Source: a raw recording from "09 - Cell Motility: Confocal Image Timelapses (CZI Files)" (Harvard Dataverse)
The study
Live cells with a constitutive red reporter were imaged hourly in hydrogels (3D culture inferred) under three conditions, Control, Stiff and CondMed (inferred: untreated, stiffened gel, conditioned medium), with three gels each and three fields per gel, in four sessions. Cell type, species and gel composition are not stated.

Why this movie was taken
It is one field of a motility collection, not chosen for what it shows: CondMed, gel 2, field 1, first session. Left (grey): red reporter, used for cell tracking, maximum projection of 27 planes (nominal step 5.67 µm). Right: the same signal in red over brightfield (middle plane only), used to track gel drift. 10x/0.30 confocal; 639 µm field, 1.07 µm/pixel; 11 frames, 1 h apart, labelled hours 2-12. Hour 0, treatment timing and dose are unknown. Contrast is fixed within the movie; the brightest parts saturate. Drift is uncorrected, so motion shared by the whole field is gel or stage drift, and brightness can change as cells enter or leave the imaged depth. Brightfield also shows objects outside that depth; large round outlines are unidentified.

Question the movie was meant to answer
Do the red cells move or change shape over these hours, beyond any shared drift?

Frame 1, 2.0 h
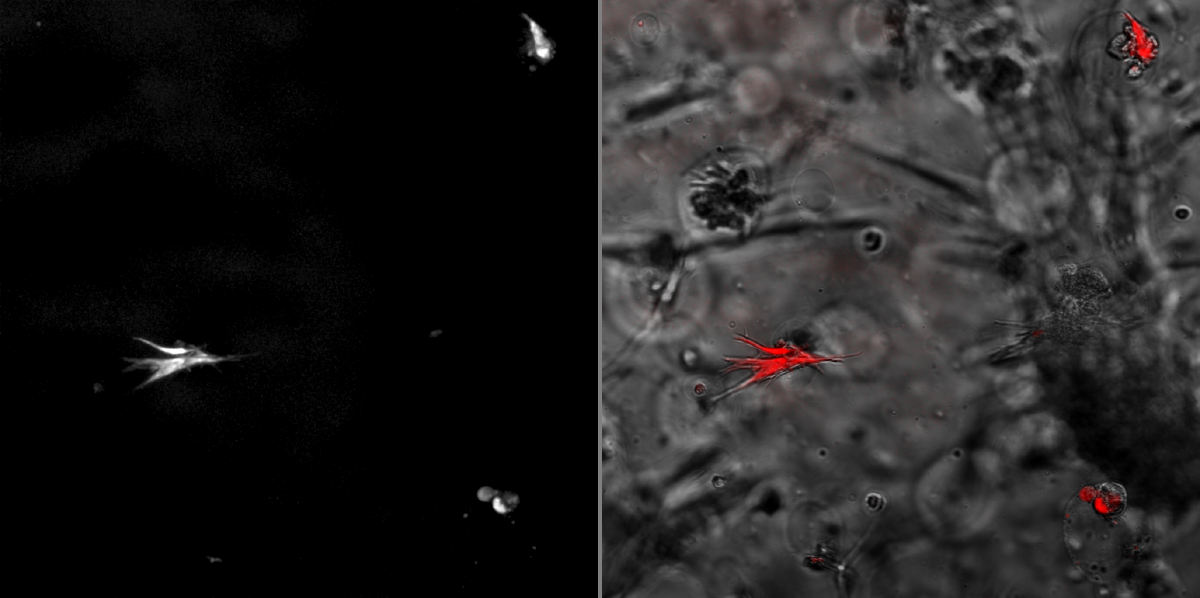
Living cells that constitutively make a red reporter sit in a hydrogel, though not all are pressed directly against it: the upper-right and lower-right cells each lie inside a larger round outline about 100 µm across, which may be a cavity or a softer inclusion. In other 3D matrices, cells extend actin- and microtubule-supported protrusions, grip the network through adhesions and pull by actomyosin contraction. Moving the cell body usually also requires pores wide enough to squeeze through, or local degradation of the gel. Conditioned medium could alter this balance through secreted factors, but its source is unknown, and this field alone cannot isolate its effect.

At 2 h the reporter cells are in different mechanical states. The left-hand cell is well spread, about 150 µm long, with several stout processes fanning out on one side and one thin taper on the other, so it has already found anchorage; its polarity does not yet reveal a direction of travel. The upper-right cell is angular against a granular cluster and sends a pointed process to the rim of its outline. At lower right, reporter fills a smooth round body and a bright crescent within a granular sphere, which could be unspread cells or the blebs and fragments of a dying one. A granular mass with spiky extensions carries only a speck of reporter, and brightfield shows other elongated, cell-like structures without it, so the reporter probably reveals only some of the cells. Motion cannot be judged yet.

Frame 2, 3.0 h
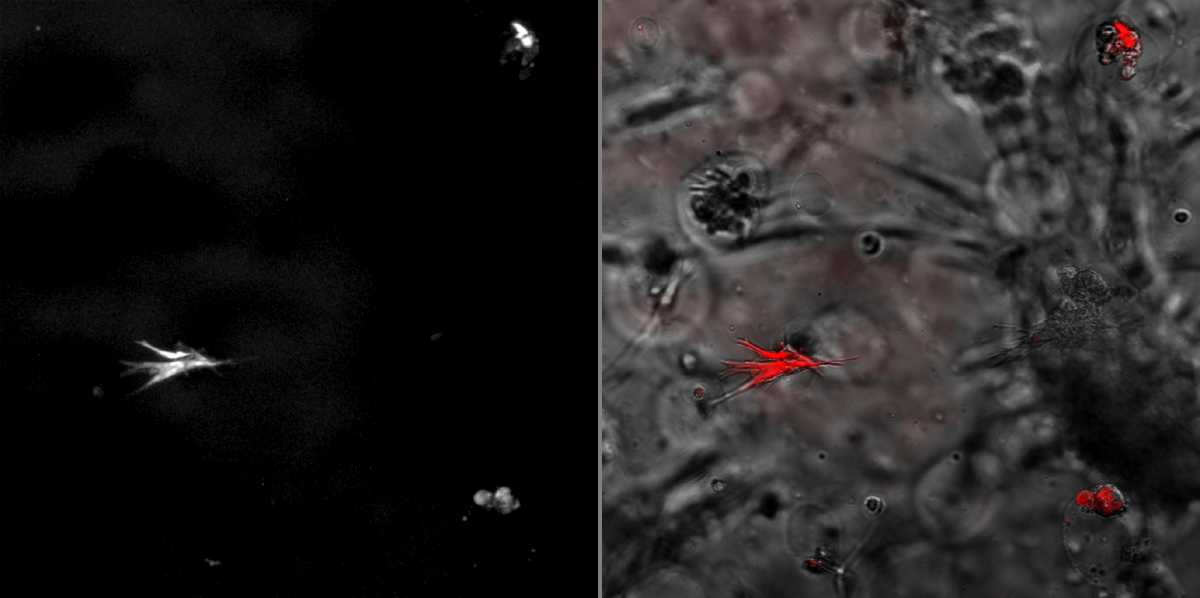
The spread cell holds its anchorage this hour, while the compact cells reorganise. The left-hand cell keeps its fan of processes and opposite taper, moving only the few micrometres that its unlabelled surroundings also move. Its adhesions and contractile tension are probably near balance, with no net migration.

The upper-right cell has changed mechanical state: its pointed process has shortened, and the reporter now fills a compact bright body with dimmer lobes trailing below. With its granular cluster it has shifted roughly 15 µm beyond the drift, toward where the process met the rim of its round outline, and now lies against that rim. A process pulling the body toward its anchor would explain the direction; contraction after loss of adhesion, with cortical blebbing, remains possible, as does early death. Either way, one such shift is not evidence of sustained migration.

At lower right, the granular sphere's bright crescent has dispersed, and reporter now spreads through more of the lumpier sphere. The group's total reporter does not fall, so this looks like redistribution or rotation rather than leakage, and not like spreading; hourly sampling cannot establish death.

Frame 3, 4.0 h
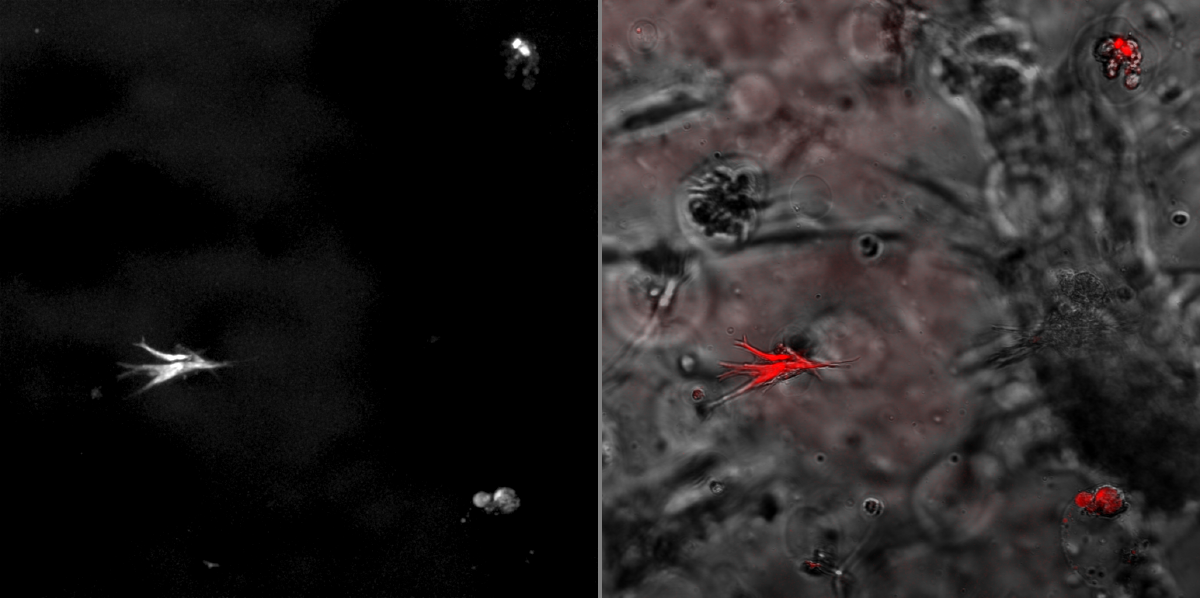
The upper-right cell is coming apart rather than migrating. Its reporter, a continuous bright body an hour ago, is now concentrated in a small bright remnant with many separate, dimmer round lobes below it, and brightfield shows a grape-like cluster. The cluster has also dropped about 10 µm beyond the drift, back off the rim it lay against at 3 h, so whatever drew it there has let go. Early death is now the better reading: in apoptosis, caspase cleavage activates ROCK1, and actomyosin contraction then blebs the cell (PMC8087448). No death marker confirms this, and sustained blebbing remains possible.

The left-hand cell keeps its fan of processes and its place, so its anchorage still holds, while reporter enters a short side branch near the tip of its uppermost process. Its opposite taper looks slightly shorter in reporter, but brightfield still shows it extending about as far, so retraction is not established.

The lower-right bodies barely change, so their rearrangement has slowed or stalled. The spiky granular mass keeps its extensions on one side while its reporter speck fades, perhaps through a depth shift.

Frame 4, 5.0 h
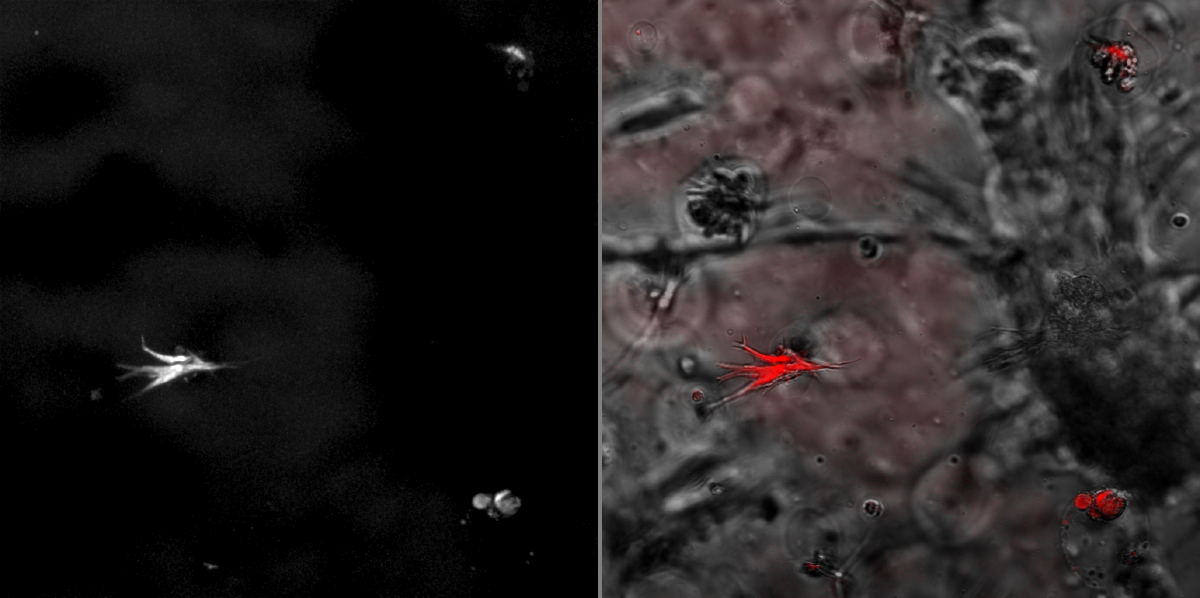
The upper-right cell is losing its reporter, yet it also begins a thin process. Its reporter signal has roughly halved in an hour: the bright remnant has shrunk to a dim, angular streak and the lobes below are much darker, while brightfield still shows the grape-like cluster in focus, within about 5 µm of its last place. Because that places it near the middle of the imaged stack, a depth shift is a poor explanation. Leakage through failing membranes, as in secondary necrosis after apoptosis, or degradation of the protein is more likely. Against simple death, two short dark prongs now point from the cluster toward the rim of its round outline, and faint reporter enters them. They could be a protrusion or a remnant drawn out as the cluster shifts, so death remains unproven.

The left-hand cell stays anchored, its fan moving only with the drift. Reporter leaves the outer tip of its uppermost process and fills the upturned side branch, so cytoplasm is moving between branches. Its taper reaches as far as before, which argues against the retraction I raised at 4 h.

At lower right, reporter again forms a bright crescent in the larger body beside the smooth round one, suggesting slow internal rearrangement, not spreading. The spiky mass keeps its extensions although its speck is almost gone.

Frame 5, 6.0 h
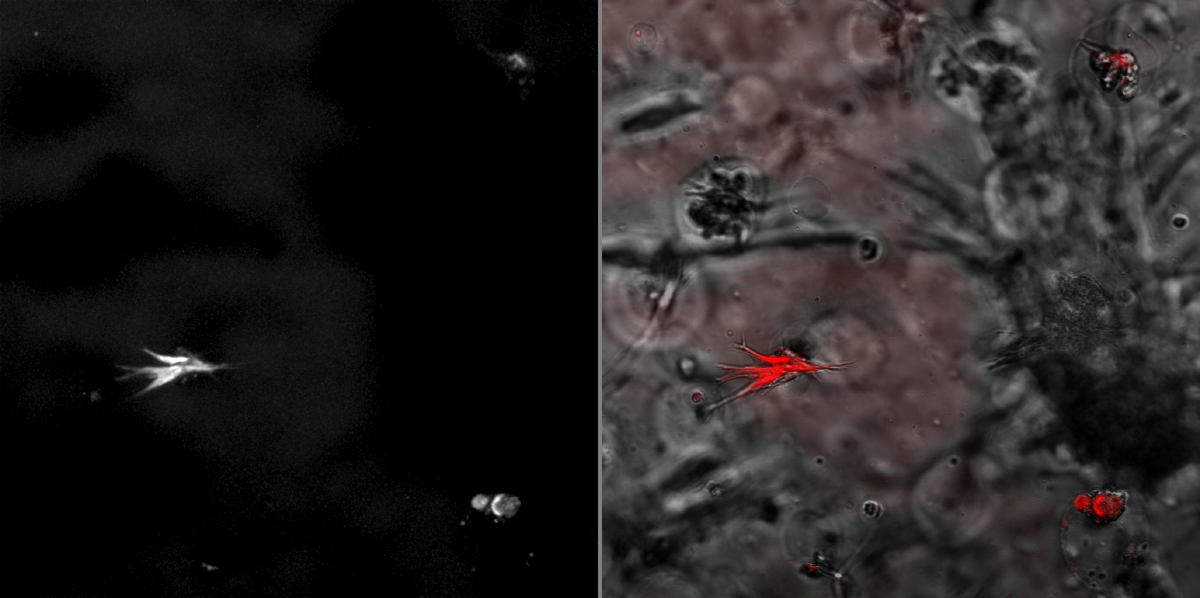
The upper-right cell probably is not simply dying: the prongs of 5 h have become a thin process that reaches the rim of its round outline. A faint reporter line, matched by a dark, straight extension in brightfield, runs roughly 25-30 µm outward from the grape-like cluster. Its tip has advanced only several micrometres while the cluster has drawn back about 7 µm beyond the drift, so the extra length comes from both outgrowth and stretching of an attached process. My preference for death at 4-5 h now looks too strong: a damaged or blebbing cell may be recovering, as stressed cells can after blebbing in culture (PMC10329692). But apoptotic cells can also put out thin protrusions once blebbing slows (PMC4490561), and another weakly labelled cell remains possible. Displacement while tethered is not migration.

The left-hand cell keeps its body, main fan and taper anchored. Reporter has thinned in the upturned tip of its uppermost process, though brightfield still shows the tip, suggesting local cytoplasmic withdrawal at most.

At lower right, the bright crescent persists and sharpens against the smooth body; neither body spreads.

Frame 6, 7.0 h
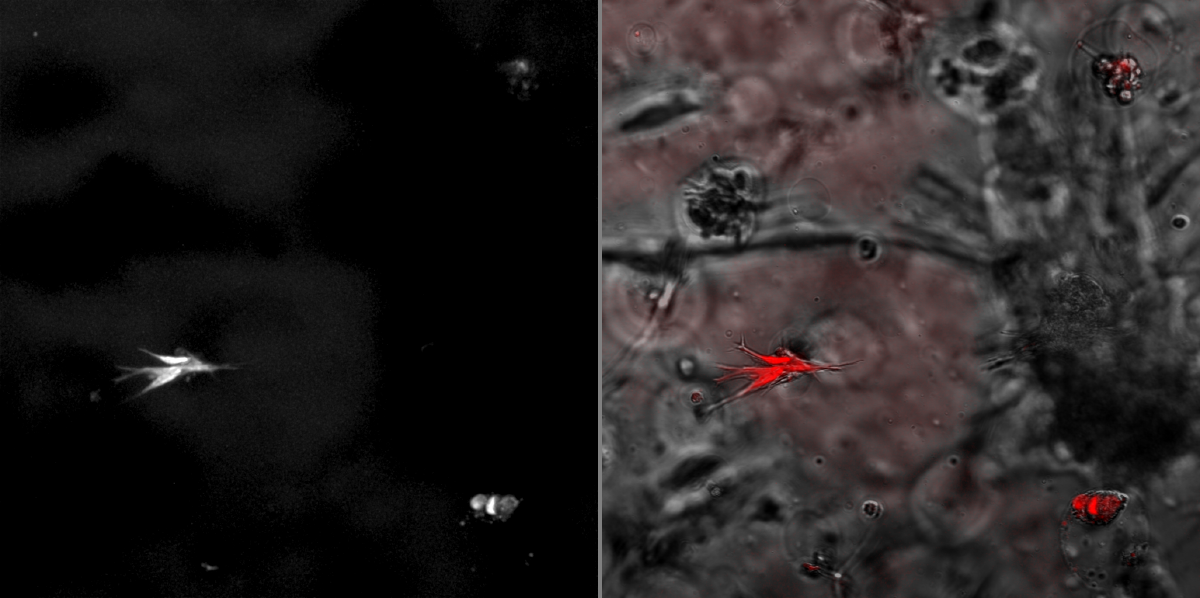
The upper-right cell gives mixed support to the recovery I suggested at 6 h. Its thin process still stands straight in brightfield, reaching from the cluster to the rim of the round outline, and it ends in a small bead that carries reporter; the shaft between no longer shows any. Reporter is otherwise scattered dimly among the lobes of a more distinctly grape-like cluster, which has moved several more micrometres from the rim. A living cell could hold such a tether by adhesion at its tip, but beads on thin processes also form on apoptotic cells (PMC4490561), and the dim reporter favours degeneration without proving it.

At lower right, the reporter crescent has become a straighter band between the bodies, and the reporter-filled region and granular sphere now look like one flatter, granular mass. Bodies pressing together, or rotation, could explain this; the mass sends out no clear protrusions and stays in place.

The unlabelled cells around the dark central-right mass rearrange their blurred strands, while nearby small spheres stay put, so drift alone does not explain it. Traction is possible, but so is movement in depth.

The left-hand cell still holds its fan and taper, now anchored without net migration for five hours.

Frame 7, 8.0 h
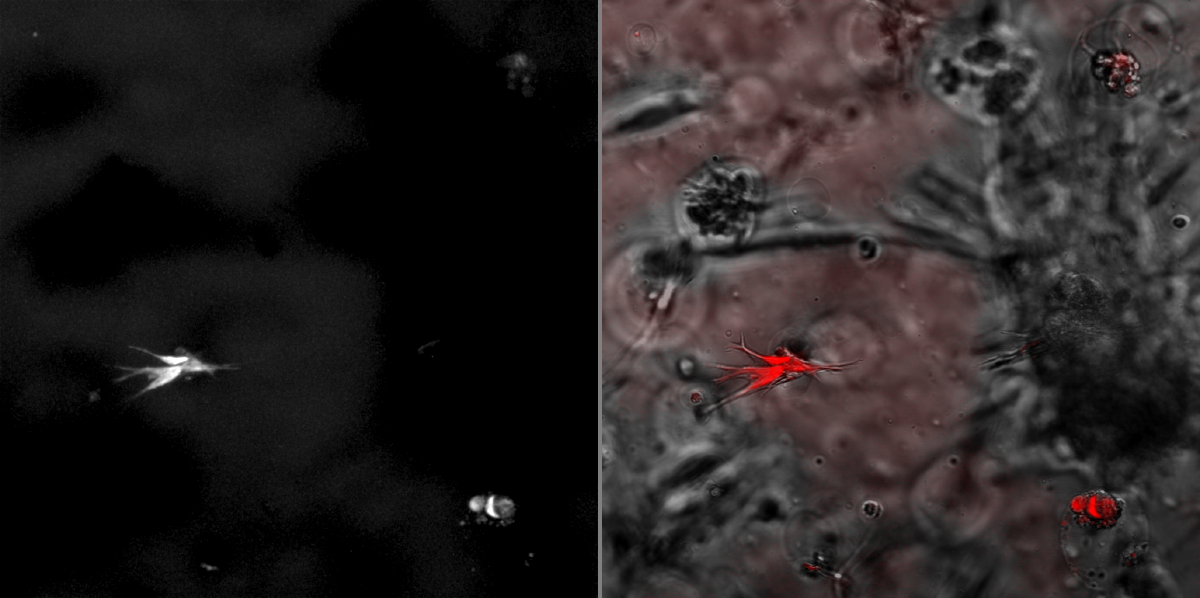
An unlabelled cell has apparently let go on one side. At 7 h its blurred strand ran from a dark swelling below the granular sphere to the left edge of the field; that visible stretch, about 45 µm and possibly longer outside the field, is now gone, and the swelling, present all along, ends the strand as a rounded dark body. In other cells, partial loss of adhesion triggers actomyosin-dependent rounding (PMC10165398), and tension could recoil a freed tail. A change in depth could contribute, but neighbouring structures stay put, so drift does not explain it.

At lower right, the 7 h flattening was temporary: the larger body is rounder again, its corner blunted and its bright crescent restored. Small reporter-bearing particles now lie more clearly around it, which suits blebbing or shed fragments.

The upper-right cell's process is still in place in brightfield, now slightly curved where it meets the rim, and a second fine filament stands up from the cluster. Neither carries clear reporter, so they show lasting attachment or residual membrane rather than proven recovery. A faint reporter streak strengthens beside the dark central-right mass, from outgrowth or a depth shift. The left-hand cell remains anchored.

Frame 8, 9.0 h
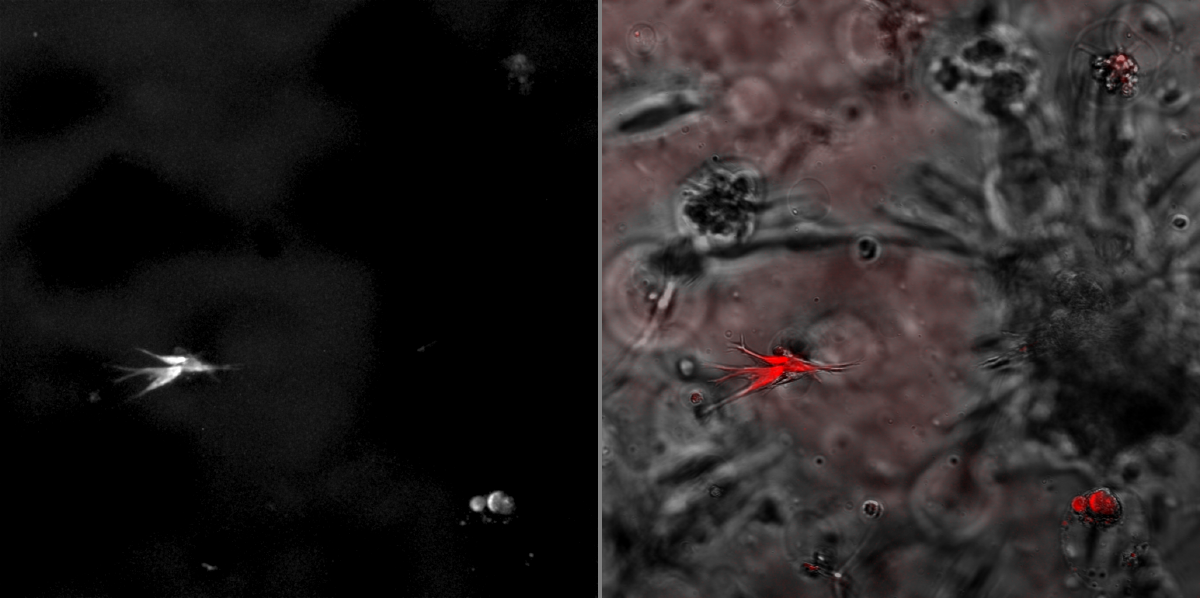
The lower-right body is redistributing its reporter while staying in place. The bright crescent seen at 8 h persists but is broader and dimmer, with reporter filling a rounded part of the larger body and the smaller smooth body beside it slightly more distinct. Cytoplasm flowing between blebs, or bodies rotating or changing depth, could do this. Nothing spreads or grips the gel, and the surrounding particles persist, so blebbing or loose fragments remain the better readings.

The faint reporter streak beside the dark central-right mass has shortened, so its strengthening at 8 h was not sustained outgrowth. The mass itself continues to reorganise: its lower-right region has opened up and neighbouring blurred strands have shifted, consistent with contraction or with movement in depth.

The unlabelled cell that let go has not re-extended; its dark end draws in by about another 8 µm along the remaining strand, consistent with continued retraction. The upper-right cluster keeps its lobes and dim reporter; its process to the rim still stands in brightfield, and a faint new filament appears on the opposite side, without reporter growing back into either. The left-hand cell holds its fan and taper, still anchored.

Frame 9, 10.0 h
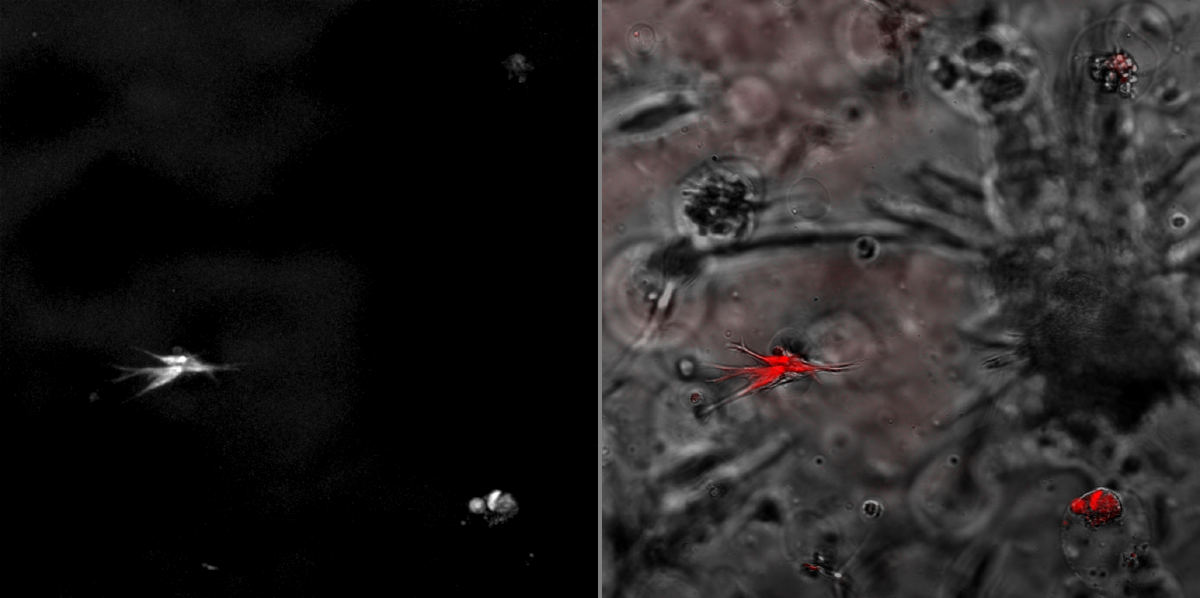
The unlabelled cells around the dark central-right mass are rearranging, probably under traction, while the reporter cells keep their bodies in place. The mass draws back along its lower-right edge by a few tens of micrometres, its strands toward the lower left become narrower and straighter, and one blurred spike on its left side appears to reach further out. Nearby small spheres hardly shift, so drift is not the cause. Actomyosin contraction with uneven adhesion turnover could produce both inward pull and outward reach, though these structures are out of focus and movement in depth could mimic part of it. The faint reporter streak beside the mass is no longer detectable, further weakening outgrowth there.

The lower-right bodies press into one flatter outline, much as at 7 h, and reporter again concentrates in a narrow band between them. This repeated deformation fits slow blebbing or shifting fragments, but passive rotation remains possible. The left-hand cell keeps its body and taper anchored, but the second process of its fan now reaches about 10 µm further in brightfield, with only thin reporter near its tip: a slow protrusion without movement of the body. The upper-right cluster keeps only faint filaments and shows no clear recovery.

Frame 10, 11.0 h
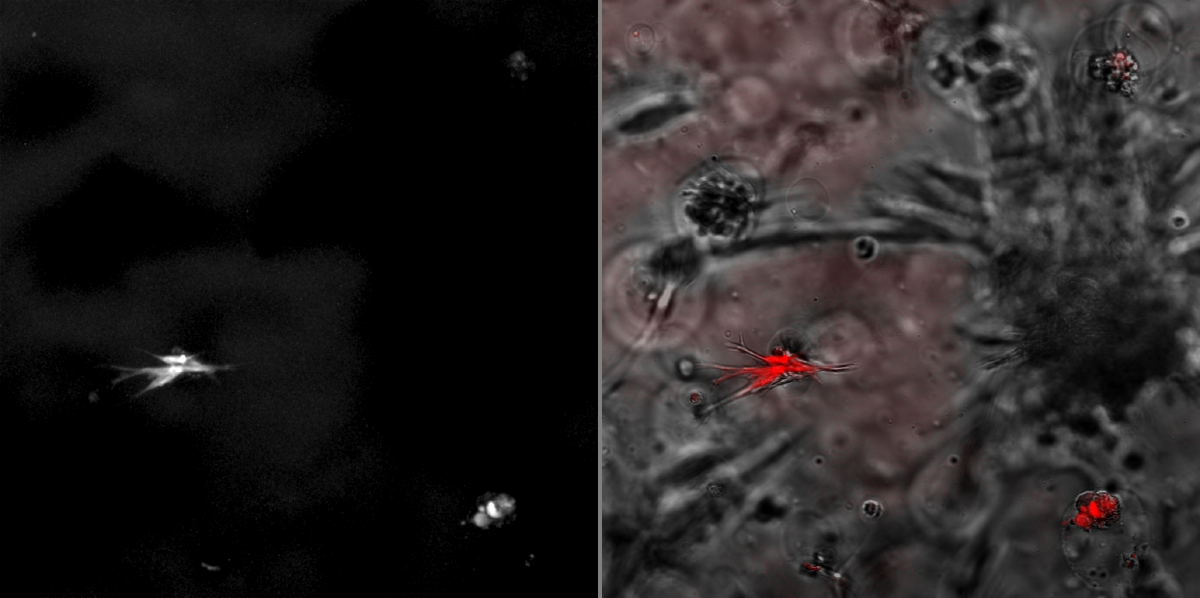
The unlabelled cells around the dark central-right mass keep an old attachment while the mass behind it shifts. A bundle of fine strands on its left side runs straight and continuous into the mass for roughly 60 µm, as it did at 8 h before its middle blurred, so this is a lasting connection seen clearly again rather than a new grip. Its tip has barely moved, and the spike just above gains no further reach, so the outward reach I suggested at 10 h has not continued. The mass meanwhile recedes by roughly another 20 µm along its lower-right edge. Contraction against fixed attachments is possible, but movement in depth could both sharpen the bundle and shift the mass.

At lower right, the flattened bodies have rounded and become lobed again. The smooth body swings about 15 µm, from beside its larger neighbour to its lower-left flank, and a reporter-poor lobe bulges where it had been, while nearby spheres stay put. Flattening has now reversed twice, which suits slow blebbing or rotating bodies; nothing spreads into the gel.

The left-hand reporter cell remains anchored, its second process keeping its new reach and its taper changing by only a few micrometres, and reporter does not return to the upper-right cluster.

